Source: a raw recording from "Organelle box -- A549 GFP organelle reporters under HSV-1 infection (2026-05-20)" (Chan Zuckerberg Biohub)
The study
Live A549 human lung adenocarcinoma cells, each well carrying one GFP-tagged organelle marker, were left uninfected or given mCherry-tagged herpes simplex virus 1 (HSV-1) at MOI 3 and imaged on a spinning-disk confocal.

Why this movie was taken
It is one of 16 fields of infected well B4 filmed with the VPS35 marker; 9 uninfected fields come from well A4. The collection allows an organelle marker, cell shape, virus signal and nuclei to be followed together. Nobody chose this field for what it shows. Top left: GFP-VPS35 (retromer / endosomes), a maximum projection that may not span the whole cell depth. Top right: label-free phase reconstructed from brightfield, one plane. Bottom left: the virus's mCherry, which fills infected cells, one plane. Bottom right: Hoechst (DNA), one plane. There are 8 frames, at 0, 3, 6, 9, 12, 15, 18 and 21 h after virus was added; 0.349 µm per pixel. Cells can move, divide or detach unseen between frames. Contrast is fixed, fluorescence is shown with gamma 0.7, and the brightest parts can saturate. Bleaching, drift and focus are not corrected. Fields of one well may overlap and are not independent replicates.

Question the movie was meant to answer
Do the VPS35 signal, cell shape, virus mCherry and nuclear DNA stain change over 21 h after HSV-1 is added, and if so when and in which cells?

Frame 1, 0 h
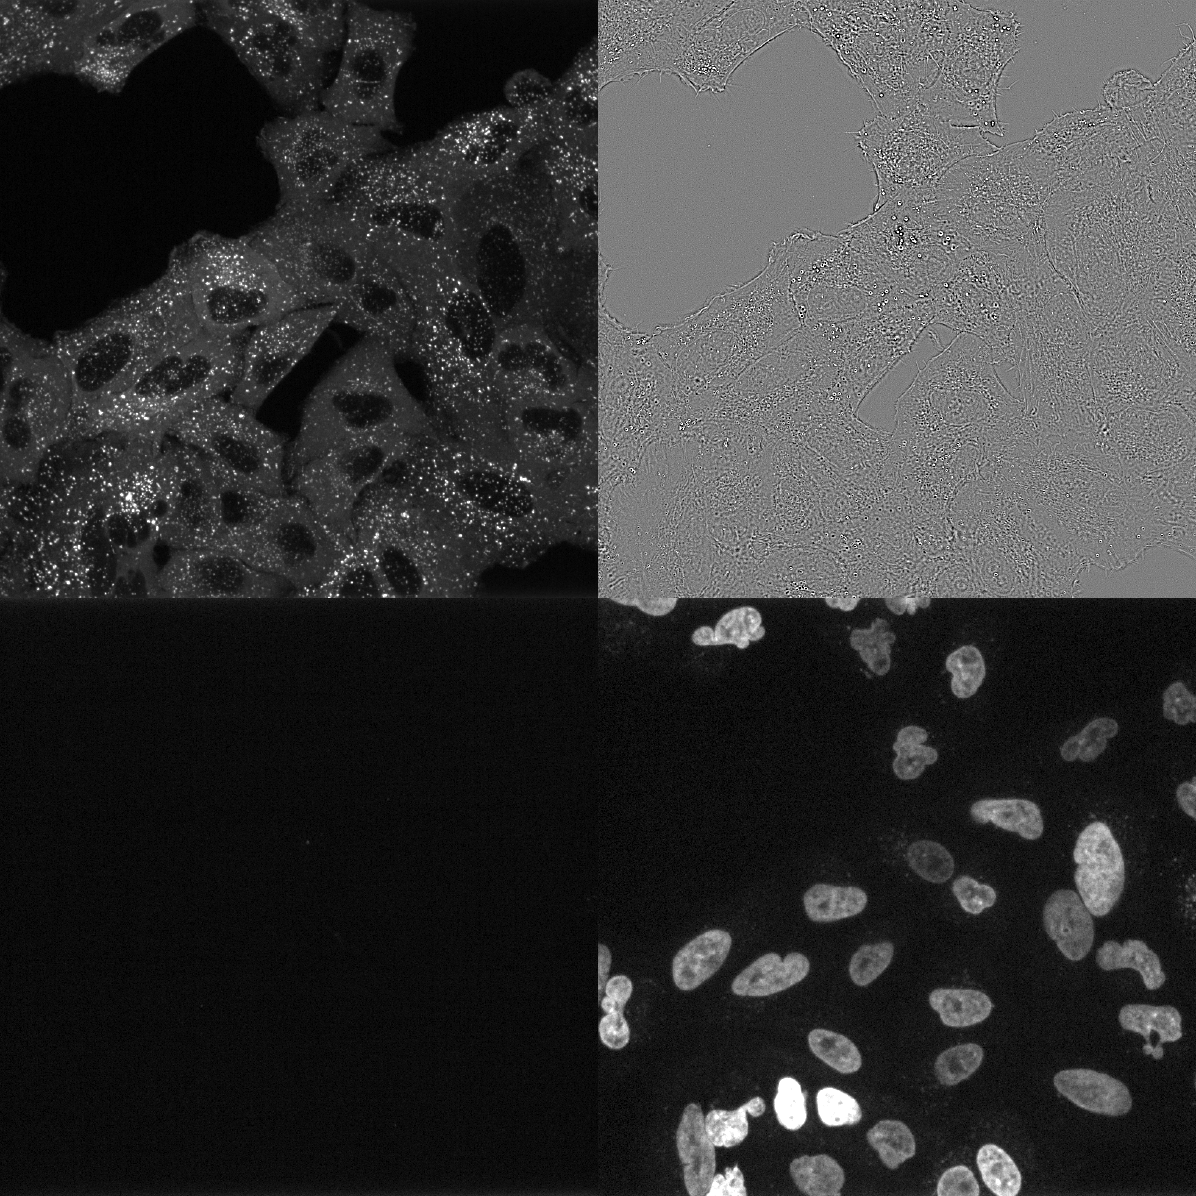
These A549 lung carcinoma cells form a flat, spread epithelial sheet with open gaps, and their retromer system looks active. Retromer, of which VPS35 is the core subunit, is recruited from the cytosol to endosomes, where it sorts cargo receptors back to the Golgi or plasma membrane and away from lysosomes. Both pools are visible: bright GFP-VPS35 puncta, scattered or clustered beside nuclei, over a dimmer cytosolic haze. Nuclei exclude the haze, so puncta seen across them probably lie above or below in the projection. Marker level and puncta number already vary between cells.

HSV-1 is known to send its capsids to nuclear pores, replicate its DNA in the nucleus, and later acquire its envelope from trans-Golgi and endosomal membranes, so infection could disturb both the endosomes and the chromatin followed here. At MOI 3, about 95% of cells should receive an infectious particle if delivery is random.

At 0 h no cell shows mCherry above background, as expected before viral genes are expressed; this does not exclude bound virions. The cells remain adherent with thin margins. Many nuclei are smooth ovals with textured chromatin, but several are lobed or budded and a few stain intensely. These irregularities are a baseline, too early to blame on infection.

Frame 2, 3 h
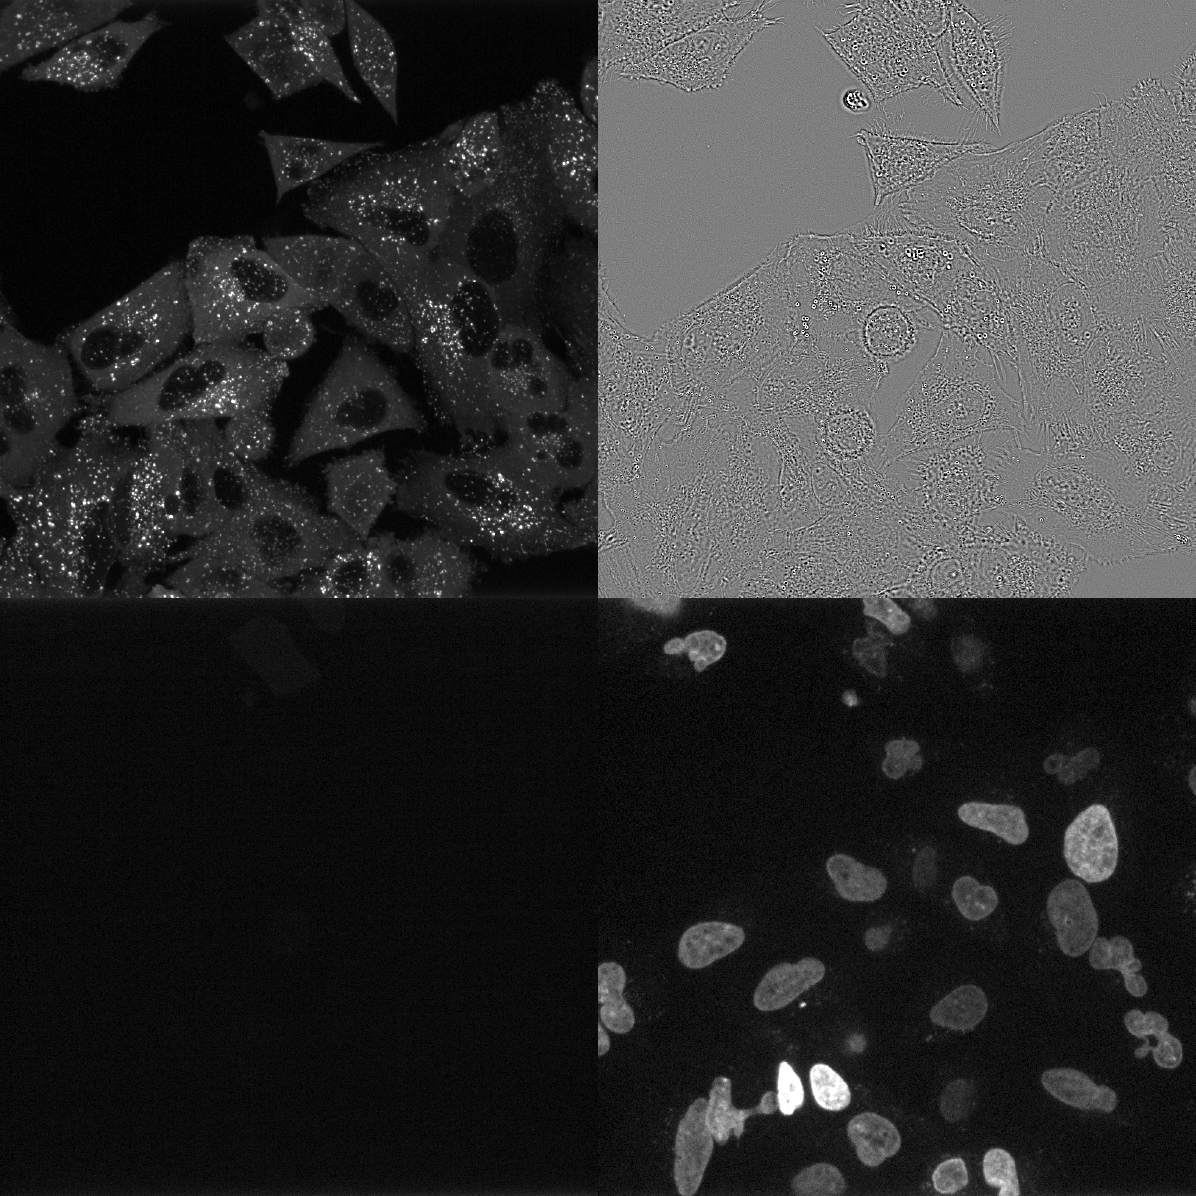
Infected cells are probably starting viral gene expression while the sheet loosens. The first mCherry, barely above background, fills a retracted cell in the upper island, part of a neighbour and, faintest of all, one of two cells that have rounded up within the sheet. That timing fits early HSV-1 expression, but other cells may be infected and still below detection.

Cells around the large gap have pulled in to angular shapes, thinning their contact with the main sheet and leaving fine retraction fibres. Uninfected fields spread over the same interval, so the retraction goes with the infected well, although most retracting cells show no mCherry and cannot be tied to virus one by one. The two round cells have small, blurred Hoechst signals; infection is the likelier cause in the mCherry-positive one, while mitosis remains possible in the other, since no chromosome figures are resolved. A small, refractile, DNA-containing body beside the island is probably a dying cell or fragment.

In several cells VPS35 puncta now concentrate beside the nucleus, with fewer at the periphery, suggesting inward endosome movement or simply cell contraction. Many nuclei stain more dimly and evenly; nuclei in uninfected fields dim too, though less, so bleaching explains part of it.

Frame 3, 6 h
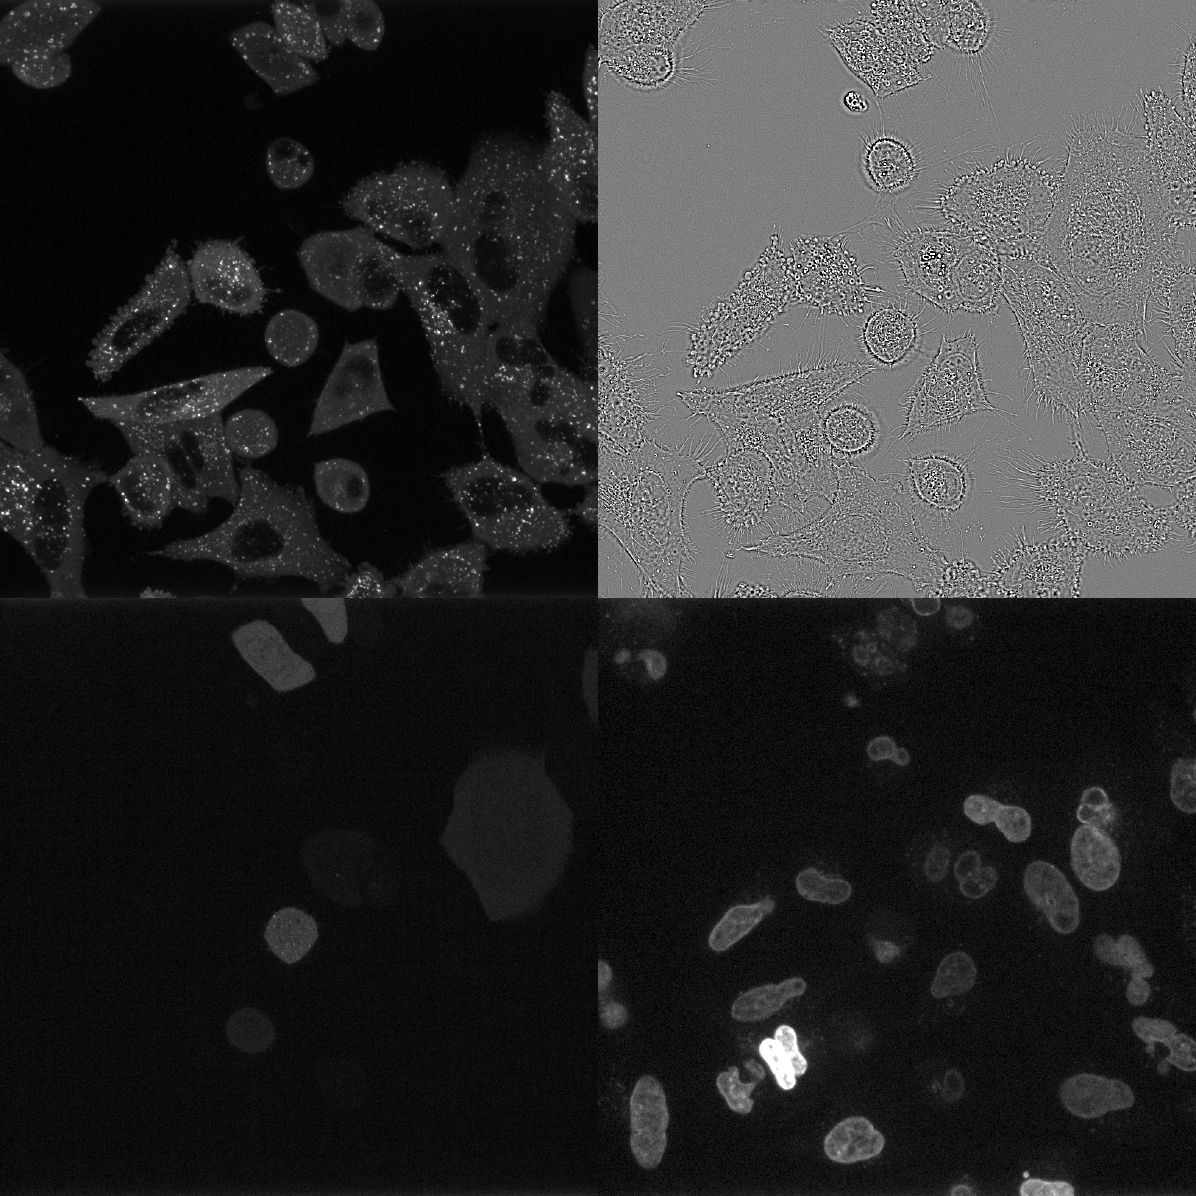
Infection has become detectable in more cells while the sheet breaks into separate cells, which suggests spreading cytopathic loss of adhesion; uninfected fields keep closing their gaps over the same hours. mCherry has risen in the two island cells and in the round cell that was barely positive at 3 h, and now appears in the second round cell too. Persistent rounding with viral expression makes mitosis unlikely in both. Faint mCherry also fills a pair near the centre and a large cell that is still flat, so reporter expression and rounding are not locked together. Many retracting, fibre-fringed cells remain below detection; they may be infected too, or pulled by failing neighbours.

The large flat cell now holds a lobed nucleus beside its original oval one, both within a single mCherry-filled outline, and the puncta-rich neighbour that had such a nucleus at 3 h is no longer separate. These two cells have probably fused.

Several nuclei now have Hoechst-stained rims around paler interiors, including those of the faintly mCherry-positive pair. In other work, HSV-1 replication compartments push host chromatin to the nuclear edge from about 4 h onward, depending on cell type (PMC6832731); here that is probable, though rims also occur without detectable mCherry.

The pair already had few bright VPS35 puncta at 3 h, so its diffuse signal is largely a baseline difference rather than new release. The central round cell has fewer bright puncta than before, but other cells keep many.

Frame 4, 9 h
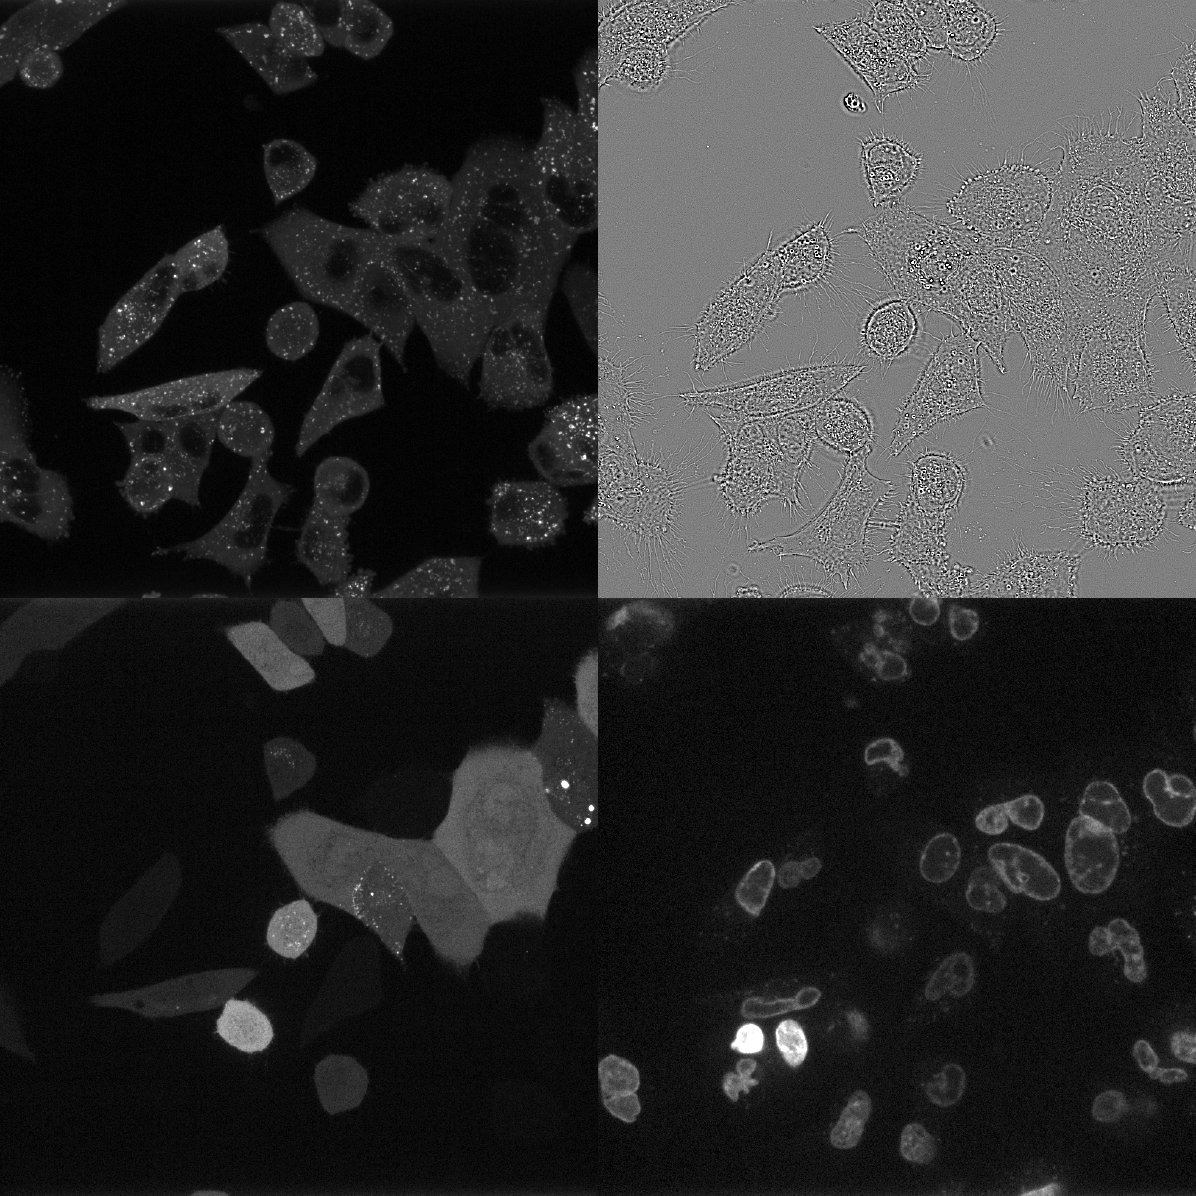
Viral gene expression is now accelerating across the field, and infected cells are joining cytoplasm. One member of the central pair has spread, and its mCherry now continues without a step into the neighbouring puncta-rich cell, which was mCherry-dark at 6 h. The pair cell's round nucleus and that neighbour's large oval nucleus lie in one evenly filled body, so the two have most likely fused. The other member of the pair stays separate as a dimmer, mCherry-speckled cell with a lobed nucleus, wedged against them. Virus-driven fusion through HSV-1 surface glycoproteins would do this.

mCherry has also risen steeply in the large flat cell and become detectable in many others, including the elongated cells left of centre. Onset is staggered, since several cells, including two with bright VPS35 puncta at the lower right, remain at or near background. Spreading of a retracted infected cell shows that early retraction can reverse.

Rimmed nuclei are now widespread, strengthening the case for chromatin pushed outward by replication compartments. The two intensely stained nuclei, which lay together at 6 h, are apart again, as they were at 0 and 3 h, so neither division nor fragmentation is needed.

The puncta-rich partner has lost its bright perinuclear VPS35 cluster on joining, leaving smaller scattered spots. That may be dilution into shared cytoplasm as well as retromer release. The large cell's puncta have hardly changed. mCherry spots in a few dim cells may be lysosomal reporter or viral assemblies.

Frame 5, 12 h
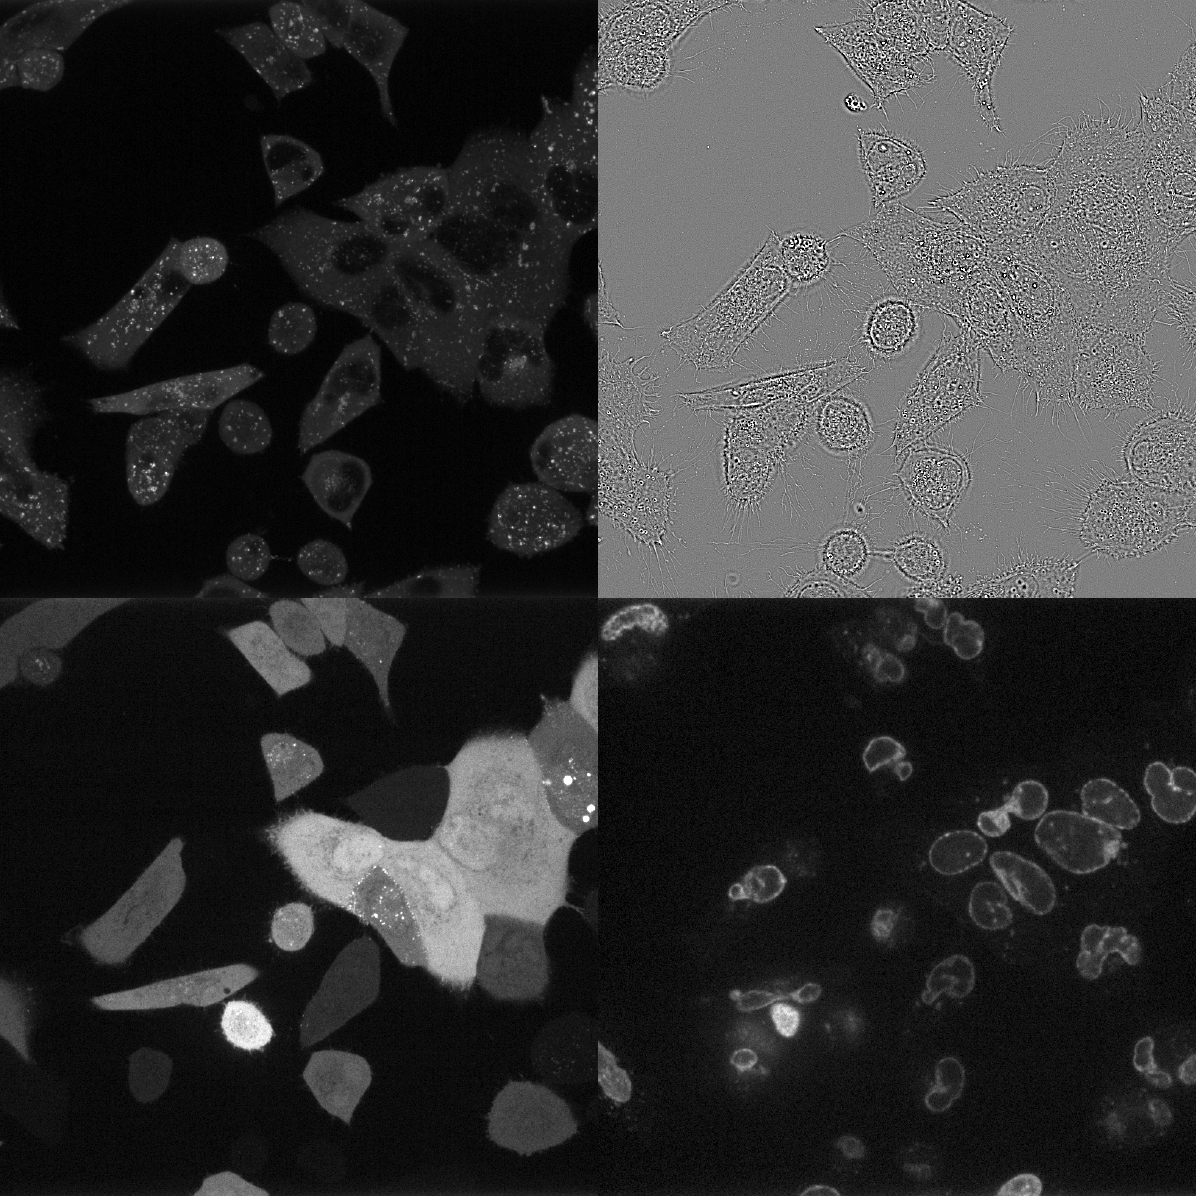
Viral gene expression is amplifying in the lead cells while later ones join. mCherry rises about 3.6-fold in the fused central cell, which overtakes the large flat cell, where it roughly doubles. It now slightly exceeds the cytoplasm in both nuclei of the fused cell together, suggesting the reporter accumulates there, though cell thickness may contribute; the same change in both fits a shared cytoplasm. The cell below the large one and a puncta-rich cell at the lower right, at or near background at 9 h, are now clearly positive.

Their hollow, thin-rimmed nuclei, some smoother and larger, fit expanding replication compartments.

The large and fused cells have an even VPS35 haze with small puncta, and bright puncta in the large cell have fallen by about two-fifths, whereas their weakly mCherry-positive neighbour keeps bright ones. The newly positive lower-right cell also keeps bright puncta, so any retromer loss probably comes after reporter onset. Both nuclei of the fused cell still exclude the GFP.

Shape still varies: an mCherry-positive round cell has respread, while two lower cells with barely detectable mCherry rounded up. A thread already linked these two at 9 h, favouring retraction over new division. One of the two intensely stained nuclei is now only a blurred glow, most likely because it has left the focal plane.

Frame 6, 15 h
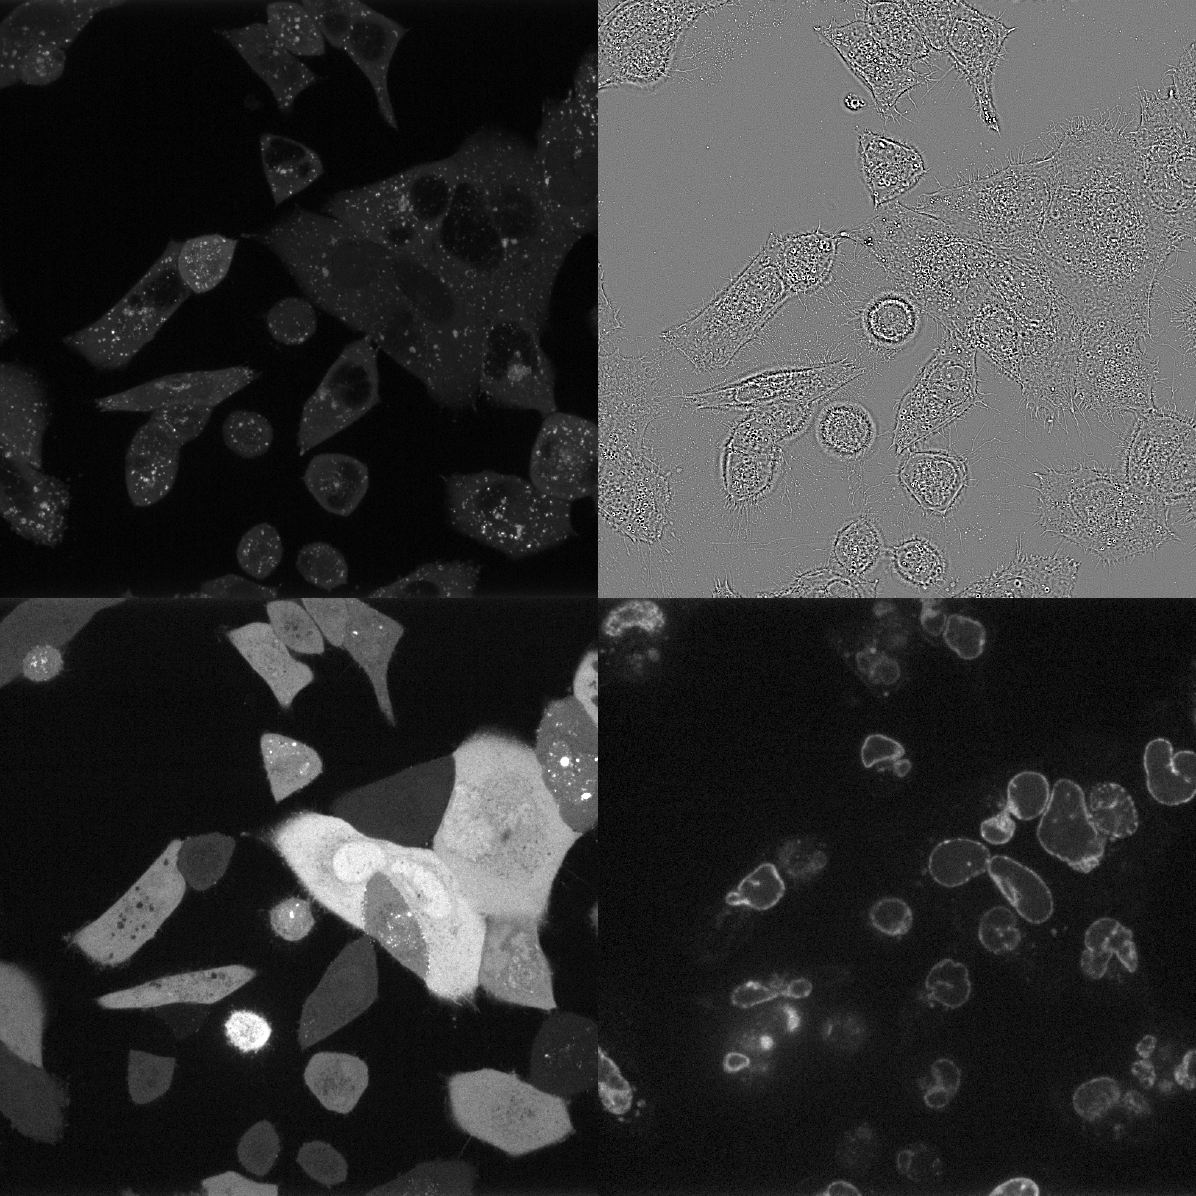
Viral expression now reaches nearly every cell but at diverging rates. mCherry rises by about a quarter to a third in both the fused central cell and the large flat cell, slower than before but not yet level. The lower-right puncta-rich cell has brightened strongly and spread, and the two lower round cells and the one beside the longer elongated cell have become clearly positive, so late onset continues.

The fused cell's nuclei are losing their barrier to GFP-VPS35: the GFP inside them climbs from about a third of the cytoplasmic level to well over half, while their Hoechst rims stay intact. A leaky nuclear envelope is the likeliest reason, and HSV-1 is known to dilate and damage nuclear pores (PMC6584977). mCherry bleed-through is unlikely, because a large-cell nucleus with about as much mCherry as these had at 12 h still looks dark. The fused cell's VPS35 puncta remain sparse, but the lower-right cell keeps bright ones despite high mCherry, so reporter level alone does not predict retromer loss.

The longer elongated cell now contains many round compartments that exclude mCherry, probably swollen vacuoles or lipid droplets; the shorter one, which already had a few, shows only several.

One nucleus of the large cell has become speckled and another has narrowed, suggesting further chromatin reorganisation. The remaining intensely stained nucleus looks smaller and a second compact spot has appeared beside it. Since its companion had blurred at 12 h, shifting focus explains this as well as fragmentation would.

